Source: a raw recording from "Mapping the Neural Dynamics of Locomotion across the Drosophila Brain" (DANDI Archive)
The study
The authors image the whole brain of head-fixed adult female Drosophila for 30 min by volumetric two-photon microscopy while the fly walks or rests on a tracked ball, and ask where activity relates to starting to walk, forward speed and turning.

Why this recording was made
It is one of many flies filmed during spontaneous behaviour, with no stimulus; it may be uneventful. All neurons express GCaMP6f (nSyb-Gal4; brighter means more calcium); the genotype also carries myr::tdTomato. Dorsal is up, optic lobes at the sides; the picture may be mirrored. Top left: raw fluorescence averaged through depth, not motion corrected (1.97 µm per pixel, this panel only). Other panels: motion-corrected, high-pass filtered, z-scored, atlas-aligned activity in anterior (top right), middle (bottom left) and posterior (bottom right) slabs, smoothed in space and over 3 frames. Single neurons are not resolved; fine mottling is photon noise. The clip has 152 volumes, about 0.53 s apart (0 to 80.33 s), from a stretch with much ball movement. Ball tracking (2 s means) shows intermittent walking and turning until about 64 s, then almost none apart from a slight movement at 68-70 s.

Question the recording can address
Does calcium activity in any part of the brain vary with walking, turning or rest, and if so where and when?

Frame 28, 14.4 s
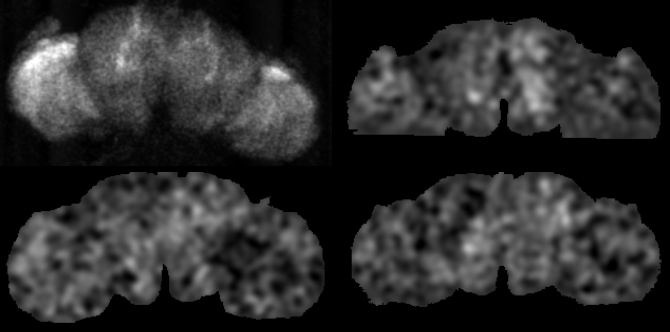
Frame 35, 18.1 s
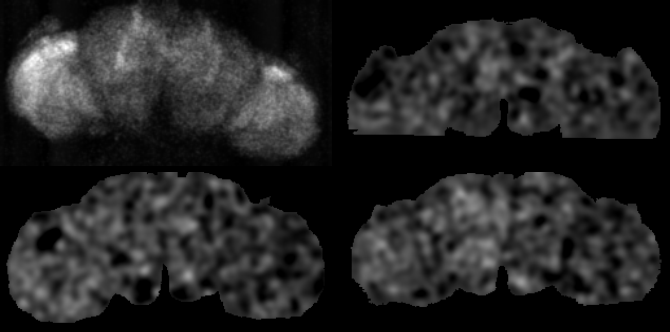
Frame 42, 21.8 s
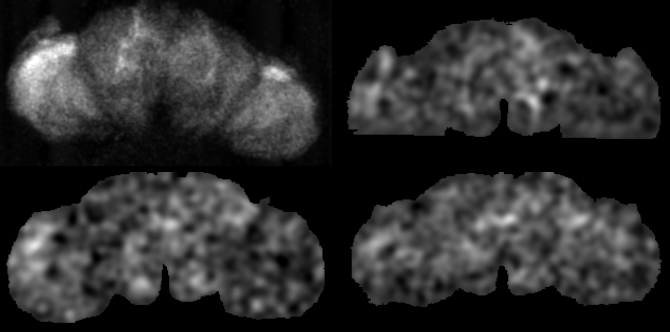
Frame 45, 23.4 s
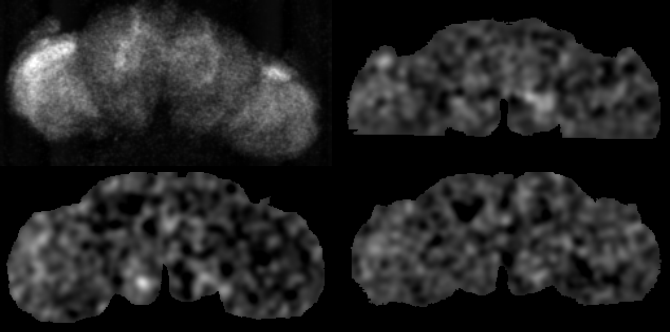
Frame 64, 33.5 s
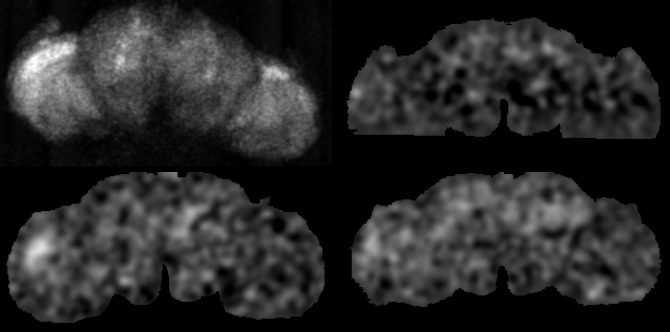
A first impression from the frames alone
A compact ventral focus switches sides within about 1.5 s while the fly keeps turning. Seen: at 22.9-23.4 s a strong compact ventral focus lies on the usually less active side. At 25.0 s it is gone and a similar focus lies on the opposite side. Turning continues at 34-36 degrees/s while forward movement drops and becomes slightly backward. Known: some descending neurons with arbors in the gnathal ganglia and lateral accessory lobes differ left to right during turns. Inference: the switch could mark a reversal in turn direction, but the record has no direction. Proboscis or neck movement is an alternative.

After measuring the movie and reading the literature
Two ventral spots overlap rather than switch sides
A bright spot low in the fly's brain seems to jump to the other side, but the second spot was already active, is not the mirror position of the first, and tends to light up with it in five of six flies, so this is more likely one lopsided state fading at two speeds than a reversal.

The reader saw a compact ventral focus on the image-left at 22.9-23.4 s and a similar one on the image-right at 25.0 s, and inferred a possible reversal of turning. The decisive tests, signed yaw and tdTomato, cannot be run on these files. One motion check also went against me: in this fly the pattern below nearly vanishes in the stillest half of frames.

Both foci are real. The left rises over about 1 s, peaks at frames 43-44 and decays over about 2 s, with image shift at most 0.3 px. The right is weaker, was already above its mean from frame 42 and outlasts the left. With the brain mean removed the right still climbs as the left falls, but both exceed 1 SD at frames 44-48. They are not mirror sites: the left is medial, the right lateral, with its own mirror partner beside the left focus. Four apparent swaps occur in this clip, within chance; counts exceed chance in 2 of 6 flies.

Across flies the medial focus of one side goes with the lateral focus of the other. With sites chosen from five flies and tested in the sixth, the left-right differences correlate negatively in 6 of 6 and beyond circular shifts in 5 of 6; fly_097 fails. Same-offset point pairs average positive. Excluding the event leaves -0.41 here. Weights from anterior and posterior slabs of five flies predict this axis in the sixth in 6 of 6, also after regressing out motion.

Along that axis the event is one lateral state: its sign changes near 21.8 s and not again before 29.8 s. The other slabs agree, though weakly at 24-25.5 s. A reversal between the foci is therefore unsupported, not excluded.

That the axis means turn direction is untested. Its map resembles known turning components and its rate of change follows turning speed in 4 of 6 flies, but its size does not, it is larger in turning than rest in only 3 of 6, and it stays offset while this fly rests.

Could processing make this? Clipping at black and 3-frame smoothing sharpen the look of a switch. Each slab averages about ten planes, so foci may lie at different depths. The clip is 80 of 1800 s, chosen for movement. Sideways brain movement could mimic the diagonal pattern; 5 of 6 flies keep it when still, this one does not.

The source paper was not opened; its abstract reports angular-velocity clusters. Nearest opened paper is Aimon 2019; only the crossed medial-lateral pairing is left as possibly new.

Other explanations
(a) Turn reversal at 23.4-25 s (first reader): about 0.1. Against: D and the held-out index keep their sign in this 1 event, and R2 was already active. For: the index is near zero at 24-25.5 s and turn sign is unknown. Cannot be run here.
(b) Residual sideways motion, roll or local ventral deformation (oesophagus, neck): about 0.2. A shift across a medial-lateral boundary would make exactly this diagonal pattern. For: r -0.09 in this fly's still half; motion terms explain 21% of D here (1-15% in the others). Against: 5 of 6 flies keep -0.32 to -0.71 when still, D correlates with x shift at only -0.31 to +0.10, held-out prediction survives motion regression (0.42-0.72), and shift during the event is small. tdTomato test unavailable.
(c) Leg, neck or proboscis feedback through ascending neurons: may coexist; untestable here.
(d) Two unrelated events: about 0.15. For: fly_097 fails the shift test, and the left-right difference of the medial pair leads that of the lateral pair here.
(e) Noise alone: under 0.05. Display clipping and 3-frame smoothing contribute to the look of a switch.

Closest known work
Nearest: PMC6395010 (Aimon 2019, passages opened): pan-neuronal GCaMP6f, left/right turning differences symmetrical and reproducible in posterior slope, gnathal ganglia and a dorsal region; inverted-V and claw-like components tied to turn direction. Same kind of lateralised pattern; it has signed turns, and the passages read do not describe a crossed medial/lateral ventral pair. That pairing is all that is left as possibly new, and only relative to what I opened.
PMC10168698 (Aimon 2023, passages opened): turning components IPS-Y and LAL-PS; GNGm lateralised mainly in forced turns.
PMC12778575 (Yang 2024, passages opened): right-left differences of DNa01, DNa02, DNb05, DNg13 and DNb06 follow rotational velocity; DNg13 axons cross the midline. Cell identity untested here.
PMC12279373 (passages opened): DNa02 right-left difference predicts turning; see-saw model.
PMC10076225 (passages opened): some ascending-neuron pairs differ with turning and project to the gnathal ganglia.
PMC10495430 (passages opened): whole-brain running signals; no ventral crossed pair in passages read.
PMC6019073 (descending-neuron anatomy; search hit only, not opened).

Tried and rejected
L1 minus R2 against turning speed: r 0.20, absolute value 0.29, not informative because the sites are not homologous. First antisymmetric principal component as turn proxy: dominated by optic-lobe asymmetry in several flies. |D| against turning speed: no relation. Fixed delay from L1 to R2: 1-2 frames here, not consistent in other flies. At the sites first chosen by eye, fly_097 gave +0.08 and -0.28 with p 0.09; with held-out sites -0.19, p 0.17. Claim that swaps are merely routine: narrowed, since 2 of 6 flies exceed chance. Middle-slab maps around D in a check are circular; D sites in a check were chosen from all six flies, but a check sites are held out and agree to within a few pixels. Exact neuropil naming not attempted; 'gnathal ganglia' is by position only.

